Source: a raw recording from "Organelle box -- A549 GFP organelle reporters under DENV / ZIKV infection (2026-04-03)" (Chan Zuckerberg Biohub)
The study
Live A549 human lung adenocarcinoma cells, each well carrying one GFP-tagged organelle marker, were imaged in 3D every 6 h on a spinning-disk confocal under four conditions: two uninfected wells, one Dengue-virus-infected and one Zika-virus-infected.

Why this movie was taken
It is one field of an uninfected control well (A1), part of a collection for comparing organelles and cell shape with and without virus. With this marker there are 18 uninfected, 8 Dengue and 9 Zika fields; fields of one well may overlap and are not independent replicates. Left panel: GFP-tagged LAMP1, a marker for lysosomes, as a maximum projection that may not span the whole cell depth; gamma 0.7, fixed contrast, brightest parts can saturate. Right panel: label-free phase of the same field, one plane. Scale 0.352 µm per pixel. Only 4 frames, at 0, 6, 12 and 18 h after the first; filming began a few hours after virus was added to the infected wells. No virus was added here. Cells can move, divide or detach unseen between frames. Bleaching, drift and focus are not corrected. The field was not chosen for what it shows and may be uneventful.

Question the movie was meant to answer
Without virus, do the LAMP1 signal, its distribution in the cells, and the cells' number and shape change over 18 h, and if so how?

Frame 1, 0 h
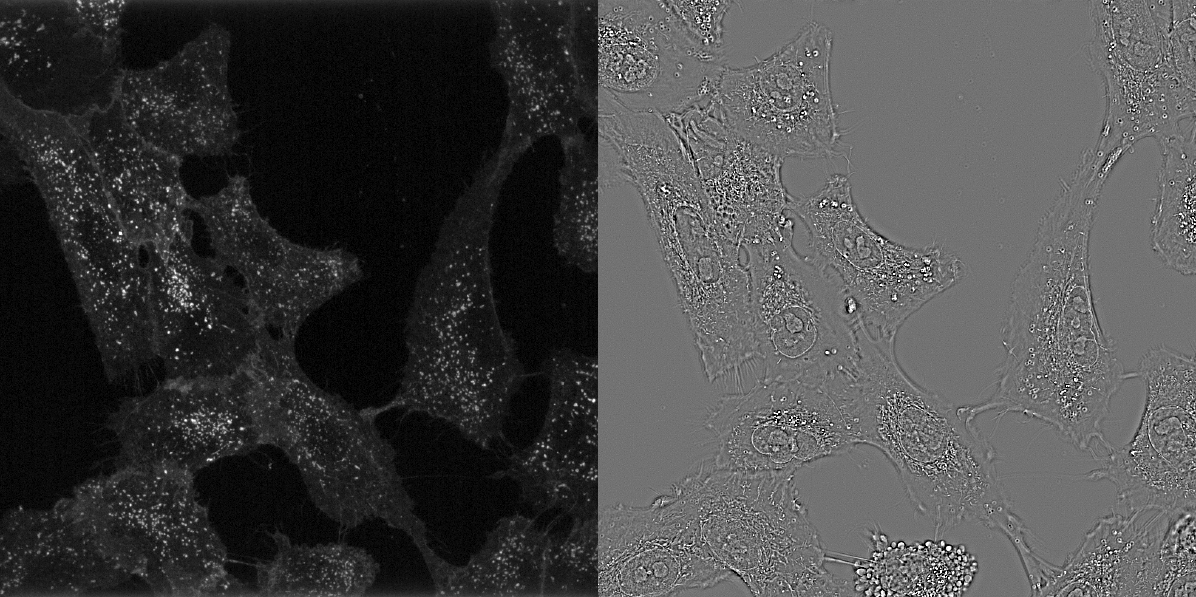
These A549 lung carcinoma cells carry GFP-LAMP1, a heavily glycosylated protein of the late endosome and lysosome membrane. Lysosomes receive cargo from endocytosis and autophagy, digest it in an acidic lumen, and travel along microtubules: dynein draws them toward the nucleus, while kinesins, recruited through BORC and Arl8, carry them outward. In other work, starvation gathers lysosomes near the nucleus, and growth-factor return sends them outward (PMC8938454). With no virus here, the field shows how much this system varies by itself over 18 h, the baseline for judging Dengue and Zika effects.

At the start, most cells look healthy, well spread and interphase, with intact nuclei and nucleoli in phase and neighbours touching around open, cell-free ground. Each cell holds many separate LAMP1 puncta, mostly scattered through the cytoplasm, although two neighbours in the central group gather many of theirs beside or over the nucleus, so positioning already differs between cells. Faint LAMP1 also outlines cell borders and fine protrusions, probably the pool passing through the plasma membrane, a normal stage for newly made LAMP1 (PMC13193097), perhaps enlarged by tagged-protein expression. One cell at the lower edge is compact and covered in refractile spheres, which suggests blebbing, possibly of a dying cell or one that has recently divided, but a single time point cannot settle that. Thin strands still join it to a neighbour.

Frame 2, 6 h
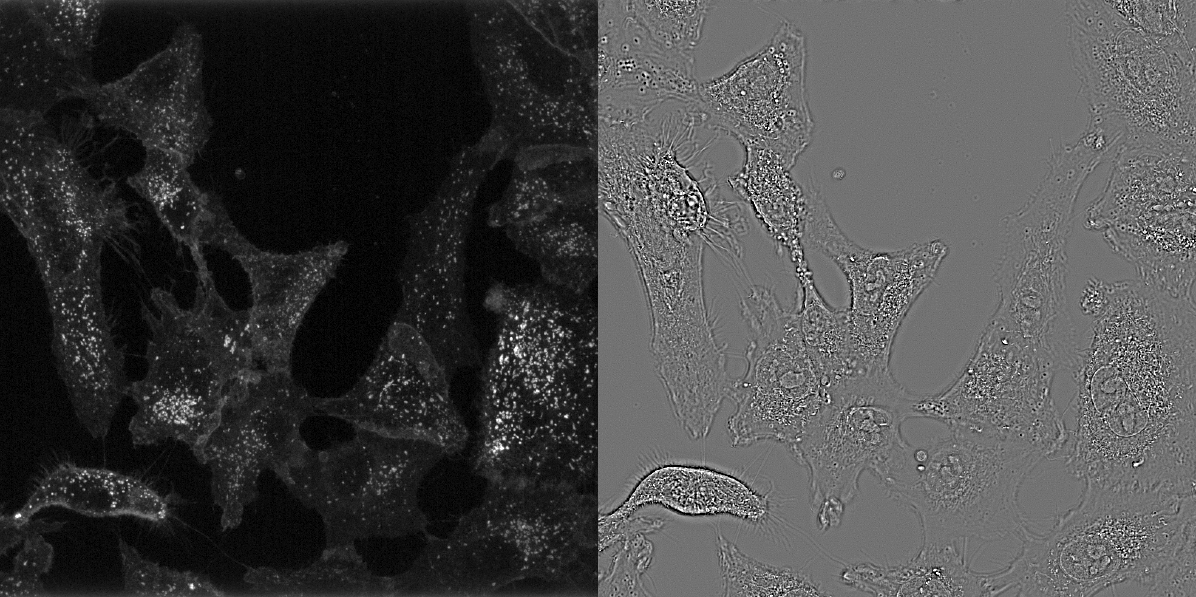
The uninfected cells are migrating and remodelling their contacts, as weakly cohesive A549 cells commonly do. In the left-hand group the sheet has pulled apart: neighbours that touched along broad borders now face open ground, bristling with fine fibres and joined by thin strands, probably adhesions left as edges retracted. At lower left, a compact, thick cell with many fibres looks strongly contracted.

Where one large spread cell lay right of centre, a slender cell and an overlapping triangular one now lie. Division or a neighbour sliding in could explain this; 6 h sampling hides which. The triangular cell carries some elongated LAMP1 structures, either tubules or lysosomes moving during acquisition.

LAMP1 stays punctate, but varies strongly between cells. One cell of the central group packs most of its puncta into a dense patch against one side of its nucleus, probably around the microtubule-organising centre, while its neighbours keep theirs scattered. A large cell at the right edge holds bright, crowded, apparently enlarged puncta, perhaps from higher expression or lysosome loading; it is probably the cell with bright puncta that was partly in view there at 0 h and has moved farther in. The blebbing cell is no longer recognisable, so its fate remains unknown.

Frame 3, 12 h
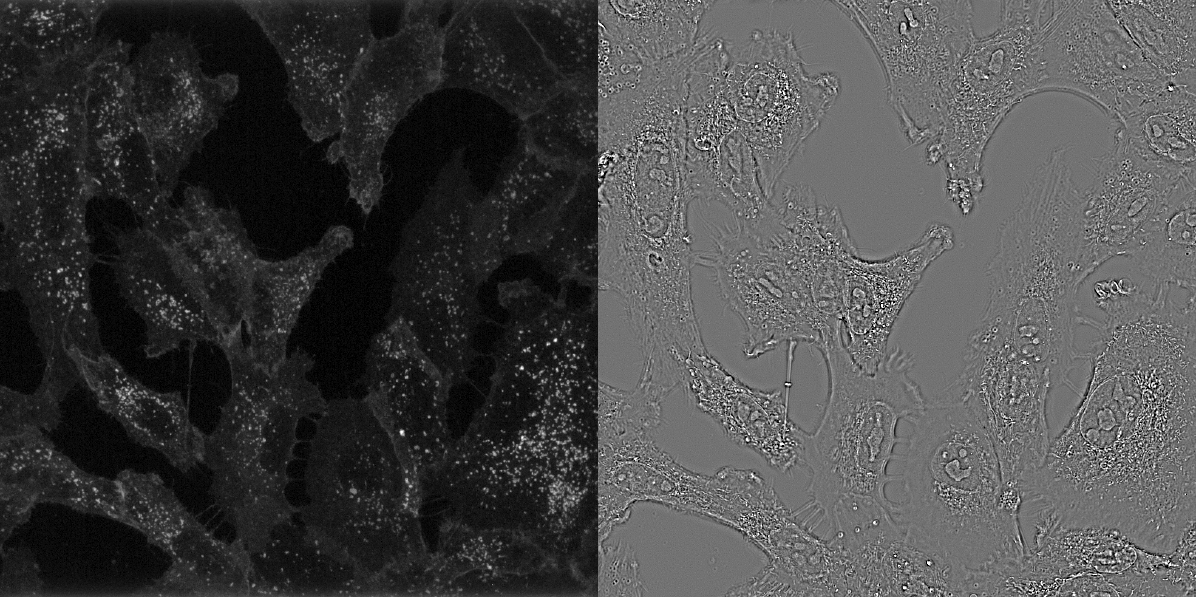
The cells keep migrating and exchanging neighbours, and the uninfected culture still looks healthy: nuclei and nucleoli remain intact, and several cells have advanced into the open ground from the top, trailing or extending tapered tips. Cells now cover about three quarters of the field, up from about 60% at 6 h. At lower left, spread, elongated cells now lie where the contracted cell was. If one is that cell, its contraction was reversible rather than a step toward death.

The central cell with the dense perinuclear LAMP1 patch can no longer be identified with confidence. Two cells near its former place, each with grouped puncta, are joined by a straight thread about 33 µm long that bears a single bead at its midpoint in phase. That arrangement favours an intercellular bridge with a midbody between two daughters, each of which would have inherited part of the lysosome pool. The division itself fell between frames, and a stretched retraction fibre with trapped material is not excluded.

The large right-hand cell has spread, and its puncta are about a fifth dimmer and less crowded. Flattening may disperse lysosomes, but puncta in the rest of the field have dimmed too, though less, so bleaching or focus could contribute. LAMP1 otherwise remains punctate, with no obvious field-wide shift toward or away from nuclei.

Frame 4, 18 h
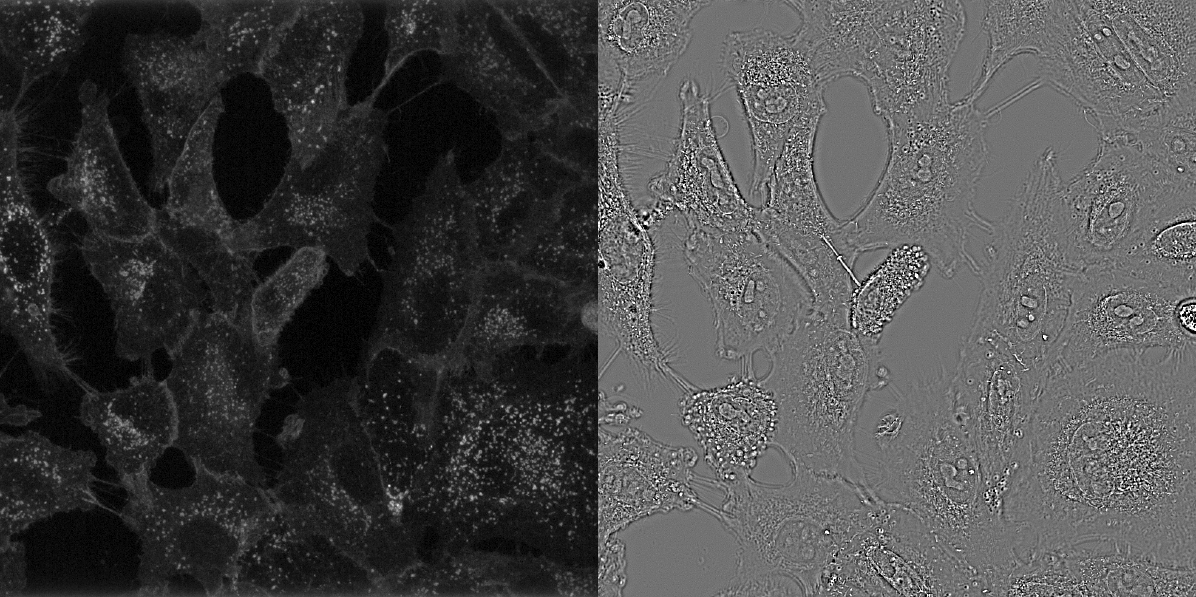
The uninfected cells keep migrating: those advancing from the top have reached the central group, enclosing an oval of open ground, while the left-hand sheet has retracted, leaving edges bristling with retraction fibres. Two cells are now thick, compact and granular: an elongated one beside the new junction and one at lower left, probably the lower cell of the threaded pair. Their LAMP1 remains punctate. The earlier thread is gone, which fits either abscission or a broken retraction fibre. A new one, about 22 µm long with a bead at its midpoint, joins the elongated cell to a neighbour and again looks like a midbody-bearing bridge. If both readings are right, these are daughters that have not fully spread after division, although contraction or stress could look the same. At the right edge lie a refractile sphere filled with diffuse LAMP1 signal and a compact oval cell; either could be mitotic, and the sphere could be dying.

Lysosomes gather beside the nucleus in several cells, including a tight central cluster, probably through dynein-driven transport, though thicker shape also crowds them in projection. The large right-hand cell stays flat, with its puncta now in a broad zone around the nucleus and few in its thin margin. Puncta are dimmer across the field, so the fall is not particular to one cell.

Over 18 h, shape and lysosome position thus vary cell by cell, without a uniform shift or widespread death; migration across the field's edges prevents a reliable growth estimate.

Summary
Lysosomes in these uninfected A549 cells are carried along microtubules by dynein and kinesins, so their positions can change with cell shape and state. Throughout the movie, GFP-LAMP1 marks separate puncta, with a fainter signal at cell borders and fibres that is probably surface protein. At 0 h most cells are spread, with scattered puncta, while one cell at the lower edge appears to be blebbing. By 6 h the left-hand group has pulled apart across retraction fibres, a contracted cell lies at lower left, one central cell packs its lysosomes beside the nucleus, and a large cell with bright, crowded puncta occupies the right edge. At 12 h cells enter from the top, and a thread with a bead at its midpoint joins two cells, probably after a division. By 18 h the incoming cells meet the central group and a second beaded thread joins another pair. Two cells are compact and granular, and several gather lysosomes beside the nucleus. Most cells remain spread with intact nuclei, so the visible changes are mainly migration, reshaping and filling of open ground.

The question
Partly. LAMP1 stays punctate in all four frames, and its distribution varies from cell to cell without an obvious uniform shift: clusters beside the nucleus appear in every frame next to cells with dispersed puncta. The signal does change: the typical contrast of a punctum falls gradually, by about a quarter over 18 h. Three other uninfected fields, from this well and another, show a similar decline of roughly 20–25%, so it is a shared trend rather than an event in this field. Bleaching, denser culture or lower reporter expression could cause it, and infected wells need the same correction. Shape clearly changes, with contracted or compact cells at 6 and 18 h and spread cells at lower left at 12 h. Cells cover about 58% of the field at 0 h and 79% at 18 h, and roughly 19 then 26 cells can be counted by eye, edge cells being uncertain. Visible entry from the top contributes and division probably does, but neither can be counted. One field with 6 h gaps cannot define the baseline for the whole well.

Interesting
1. The large right-hand cell is rich in puncta, very flat at 12 and 18 h, and may have a lobed nucleus or more than one. It could be polyploid or senescent, with an expanded lysosome pool, or simply express more reporter. A large flat cell with three nuclei in another uninfected field of this well shows that such cells occur without virus. Low confidence; test with DNA staining, senescence-associated β-galactosidase and endogenous LAMP1.

2. Beaded threads, about 33 µm long at 12 h and 22 µm at 18 h, each carry one bead at the midpoint and end on a cell at both sides; LAMP1 marks them only faintly. They are probably midbody-bearing bridges, though retraction fibres are not excluded. A similar beaded thread appears in another uninfected field. Moderate confidence; image every few minutes with tubulin and a midbody marker such as MKLP1.

3. Granular, bleb-like surfaces appear on the lower cell at 0 h and on two compact cells at 18 h, where LAMP1 is still punctate. One of the 18 h cells ends a beaded thread and the other probably ended the 12 h thread, so this surface may mark daughters that have not yet respread. In other uninfected fields, similar cells are gone or have spread by the next frame, or, in one case, seem to shrink and break into blebs, so the look alone does not tell division from death. Moderate to low confidence; test with frequent imaging, a caspase-3 reporter and a histone marker. It matters because similar cells in infected wells could be misread as viral damage.

